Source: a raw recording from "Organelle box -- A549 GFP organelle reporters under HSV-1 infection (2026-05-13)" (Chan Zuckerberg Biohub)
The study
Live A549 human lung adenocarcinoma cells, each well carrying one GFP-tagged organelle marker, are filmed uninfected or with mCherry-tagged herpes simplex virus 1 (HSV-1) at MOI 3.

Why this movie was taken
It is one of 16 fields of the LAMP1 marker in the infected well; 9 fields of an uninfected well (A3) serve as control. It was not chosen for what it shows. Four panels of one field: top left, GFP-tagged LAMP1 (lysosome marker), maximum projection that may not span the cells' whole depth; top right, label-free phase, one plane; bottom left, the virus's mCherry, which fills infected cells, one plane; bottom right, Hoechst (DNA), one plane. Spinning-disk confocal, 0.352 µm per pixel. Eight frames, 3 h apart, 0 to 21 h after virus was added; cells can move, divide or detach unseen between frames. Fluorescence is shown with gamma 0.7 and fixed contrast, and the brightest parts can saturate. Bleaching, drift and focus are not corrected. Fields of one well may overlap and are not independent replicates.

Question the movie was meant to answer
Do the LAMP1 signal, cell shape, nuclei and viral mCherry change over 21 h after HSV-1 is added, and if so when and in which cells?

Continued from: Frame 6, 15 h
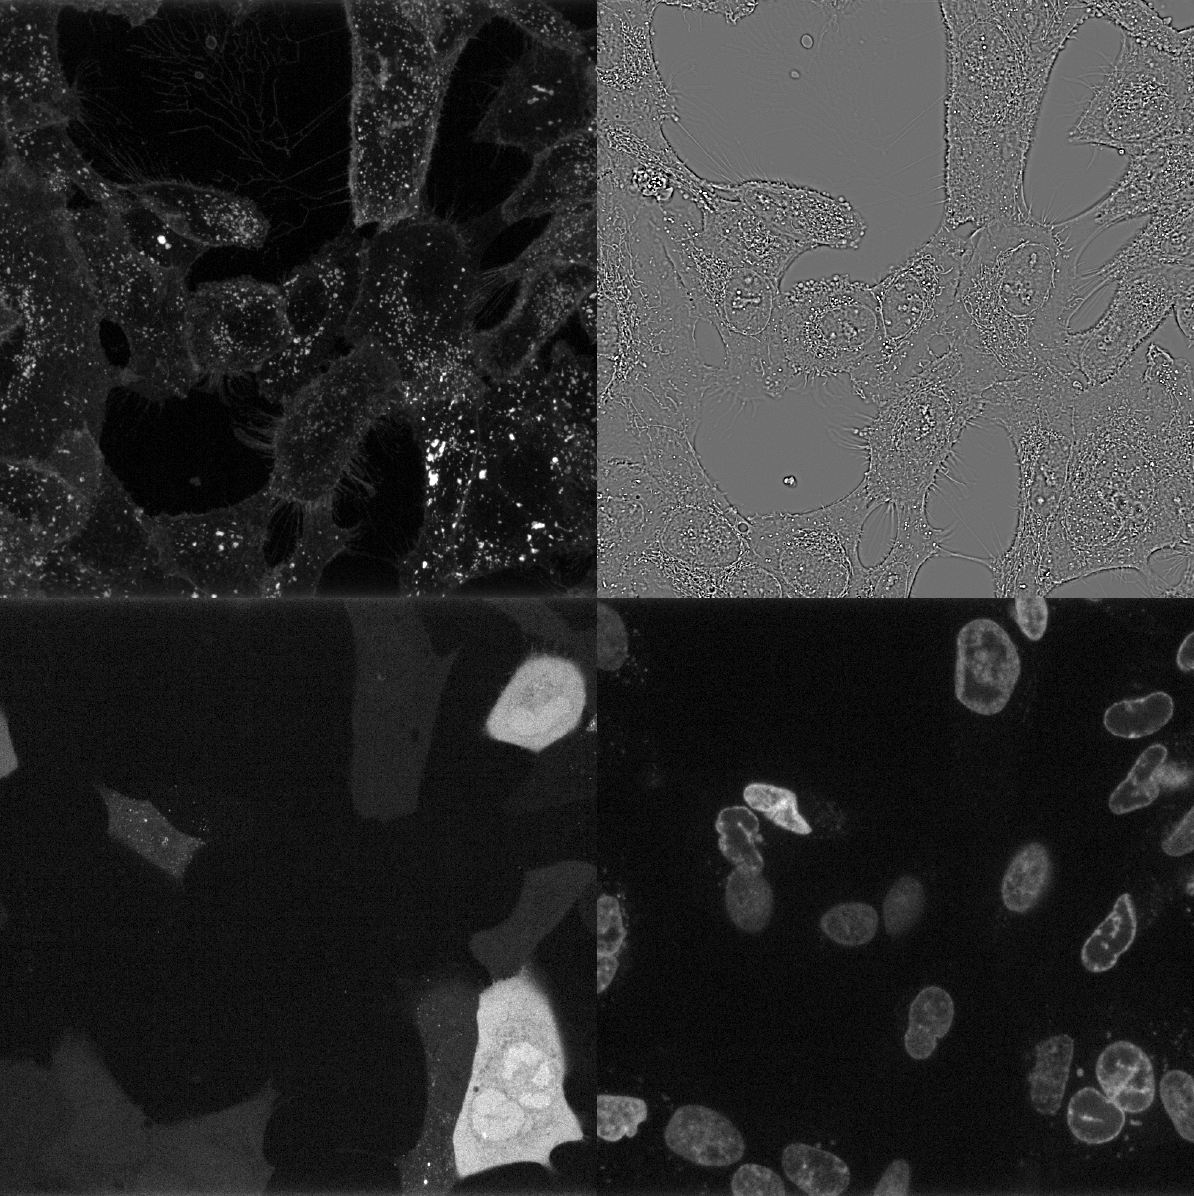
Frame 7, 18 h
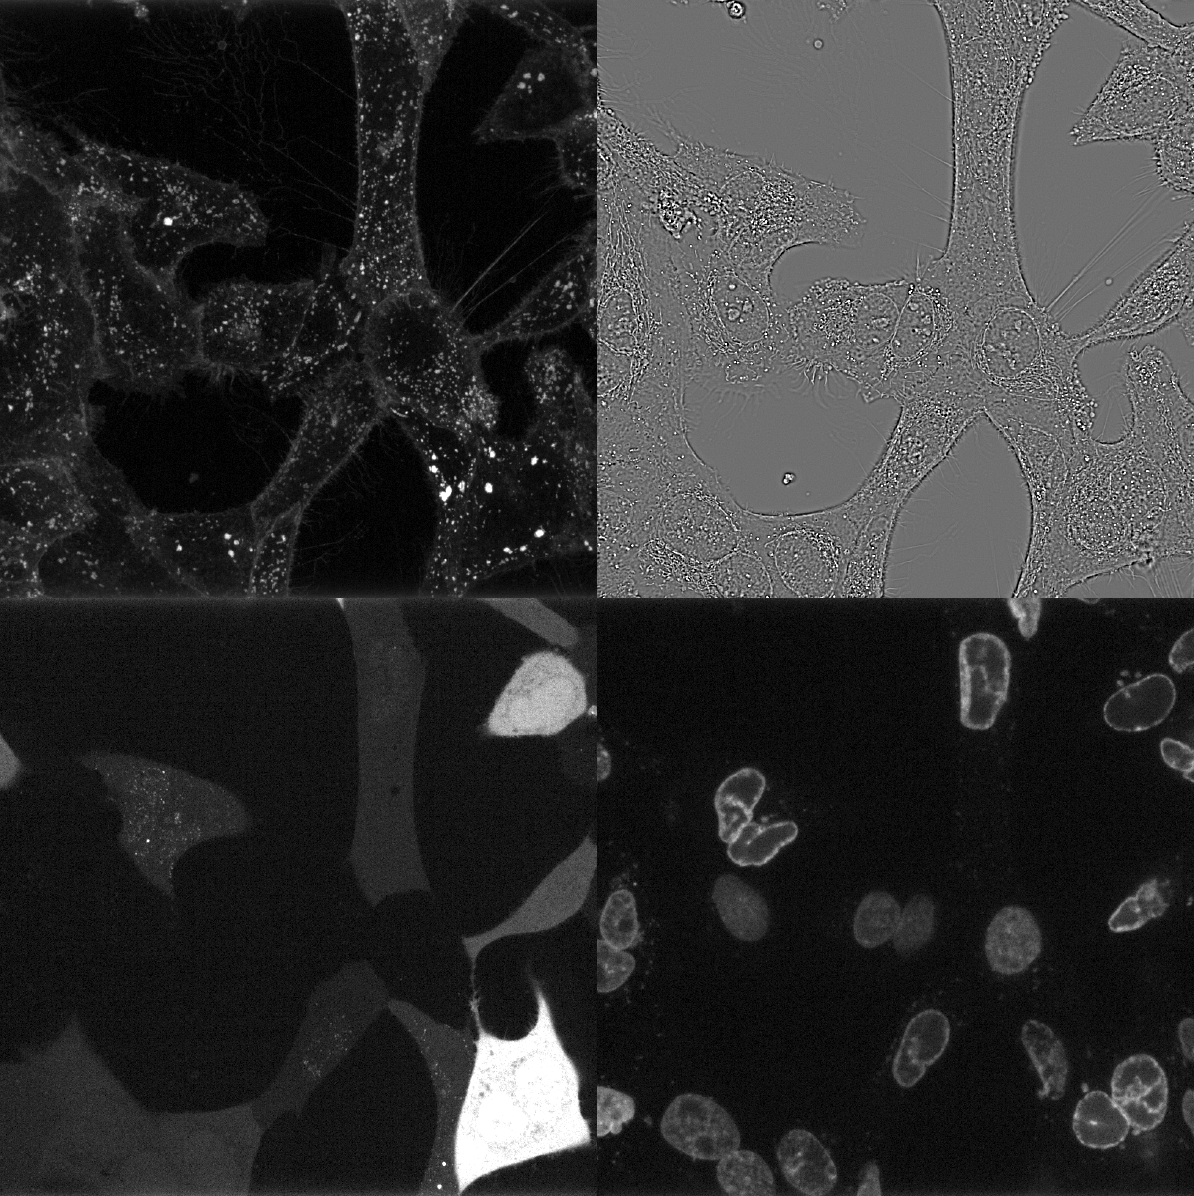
Late infection is now drawing in cells that had looked uninfected and pulling the sheet apart; bare substrate, about 7% at 6 h, now covers about a quarter of the field. The bilobed-nucleus cell, contracted but reporter-negative at 15 h, has stretched between two gaps and become faintly mCherry-positive, its nucleus now a rim with a few clumps and a scatter of faint mCherry foci mostly within its outline. Like the migratory cell, it changed shape before its reporter appeared. The migratory cell's central chromatin clump has broken into strands along a sharper rim as mCherry rises.

The Hoechst-bright nucleus is no longer recognisable: two hollow nuclei lie where it adjoined the lobed one, so it probably marginated within 3 h. At 15 h a LAMP1-lined border and a sharp mCherry edge separated the two cells; now neither is visible and mCherry runs through the combined territory. This suggests cell fusion that shared one cell's reporter, though adjacent expressing cells remain possible.

The brightest cell, now saturated, has retracted into concave edges, leaving thin strands toward its brightening upper neighbour. Its LAMP1 sits in fewer, large clumps, as lysosome coalescence would produce. Several central cells remain mCherry-negative with intact chromatin, so infection is still uneven.

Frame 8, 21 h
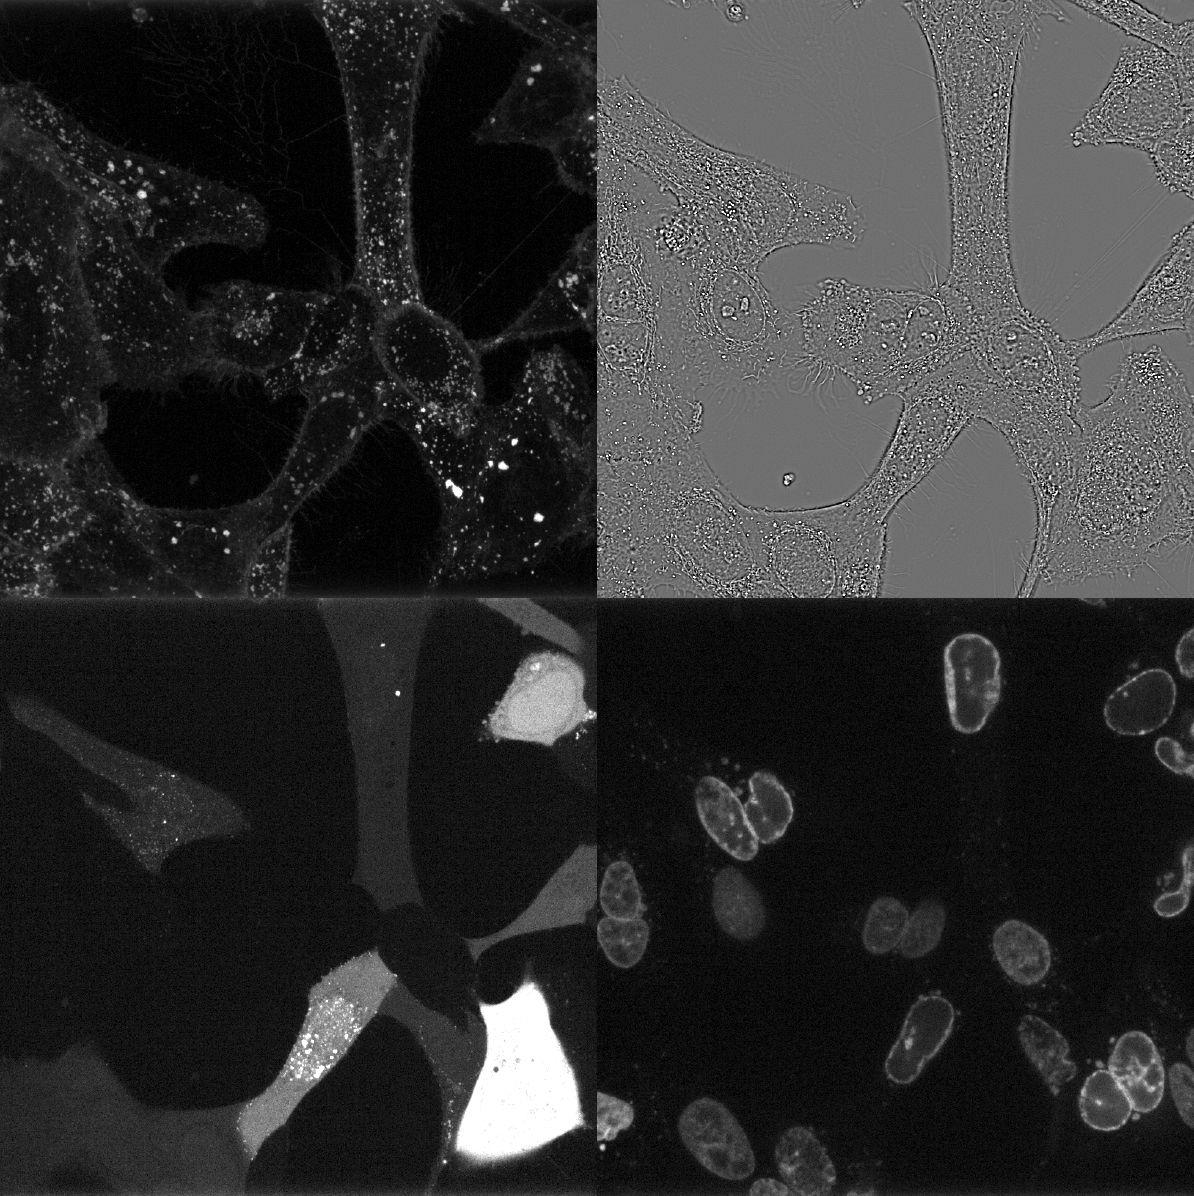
Viral expression is accelerating in the cell stretched between two gaps: barely mCherry-positive at 18 h, it now glows throughout, and its few faint foci have become many bright ones. About 80% of their area lies within the outline of the elongated nucleus, where Hoechst is reduced to a rim and one clump, and they do not coincide with LAMP1. They are therefore probably nuclear protein assemblies rather than lysosomes, though bodies just above or below the nucleus are possible.

Late-stage cells are following different courses. In the smooth-edged cell mCherry is about 1.6 times as strong in the nucleus as around it, up from 1.25 at 15 h, and the nucleus is half again larger in plane than at 12 h; small blebs or vesicles now fringe the cell, suggesting surface damage or shedding. The brightest cell has shifted about 7 µm toward its upper neighbour at nearly constant area, its strand reduced to a faint remnant, so it remains attached and mobile with clumped LAMP1. The lobed nucleus and its partner have become smoother ovals, still under one continuous mCherry territory, so lobing was not a fixed endpoint.

Several central cells remain reporter-negative with textured chromatin and fine LAMP1 puncta. One of them now has a brighter Hoechst rim, like the bilobed nucleus just before its reporter appeared, so silent infection is probable there.

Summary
HSV-1 delivers DNA to the nucleus, where viral transcription and replication reshape host chromatin; mCherry reports expression only after protein accumulates. From 0 to 6 h the A549 cells crawled, closed gaps and began to reopen others, and showed no reporter, although one kidney-shaped nucleus at 6 h already had rim-concentrated DNA. At 9 h a minority became mCherry-positive, with hollow nuclei in several. By 12 to 15 h expression rose and spread unevenly; in the brightest cell at 15 h mCherry concentrated in nuclear lobes that Hoechst avoided, probably viral replication compartments. LAMP1 gathered into large clumps in the smooth-edged positive cell by 12 h and in the left and brightest cells and a neighbour by 15 h. Migratory and bilobed-nucleus cells changed shape before becoming positive at 15 and 18 h. Two cells probably fused by 18 h. By 21 h infected cells ranged from faint to saturated, many stretched around wide gaps yet still attached, while several central cells stayed negative with textured chromatin.

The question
Largely answered for mCherry and nuclei, partly for shape and LAMP1. Viral mCherry is absent through 6 h, appears at 9 h and intensifies to 21 h in a growing subset; three uninfected fields show none. Nuclei marginate from 9 h, mainly in reporter-positive cells, and the uninfected fields examined show no comparable hollow nuclei. Bare substrate fell from 21% to 7% by 6 h, then rose to 32%, whereas the uninfected fields ended at 1 to 12%, so later retraction fits infection. Mean LAMP1 signal falls in both wells, so bleaching or other well-wide dimming cannot be excluded. LAMP1 objects of at least 5 µm² rose from about 0.3 to 0.9 per 1,000 µm² of cell, rose in a second infected field, and fell in the uninfected ones; at 21 h they were about three times denser in mCherry-positive areas. Clumping therefore goes with infection but is not universal: bright clusters also preceded mCherry in one cell, and the migratory cell kept mostly small puncta. One well per condition cannot establish cause.

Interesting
First, chromatin remodelling and reporter level seem uncoupled. The migratory cell remained faint at 21 h with a hollow nucleus, while the brightest cell retained internal chromatin bars. Replication and reporter expression may progress separately, or reporter delivery may vary. Moderately sure; film shorter intervals with an ICP8 replication marker, and block viral DNA polymerase.

Second, mCherry filled nuclear lobes in one cell at 15 h but formed many foci over another nucleus, faint at 18 h and bright at 21 h. About 80% of foci area lies within that nucleus and away from LAMP1, so nuclear assemblies are likely. Some tagged capsid proteins aggregate in nuclei [PMC3432071], but this virus's tag is not stated. Use z-stacks with ICP8, capsid and lamin staining.

Third, central cells, including a close pair of nuclei, stayed negative beside infected neighbours. At a true MOI of 3, random infection would leave about 5% uninfected, so lower effective dose, silent infection or antiviral restriction is possible. One negative cell's brightening Hoechst rim at 21 h favours silent infection there. Low confidence from one field; count all fields, stain ICP4 and inhibit JAK signalling.

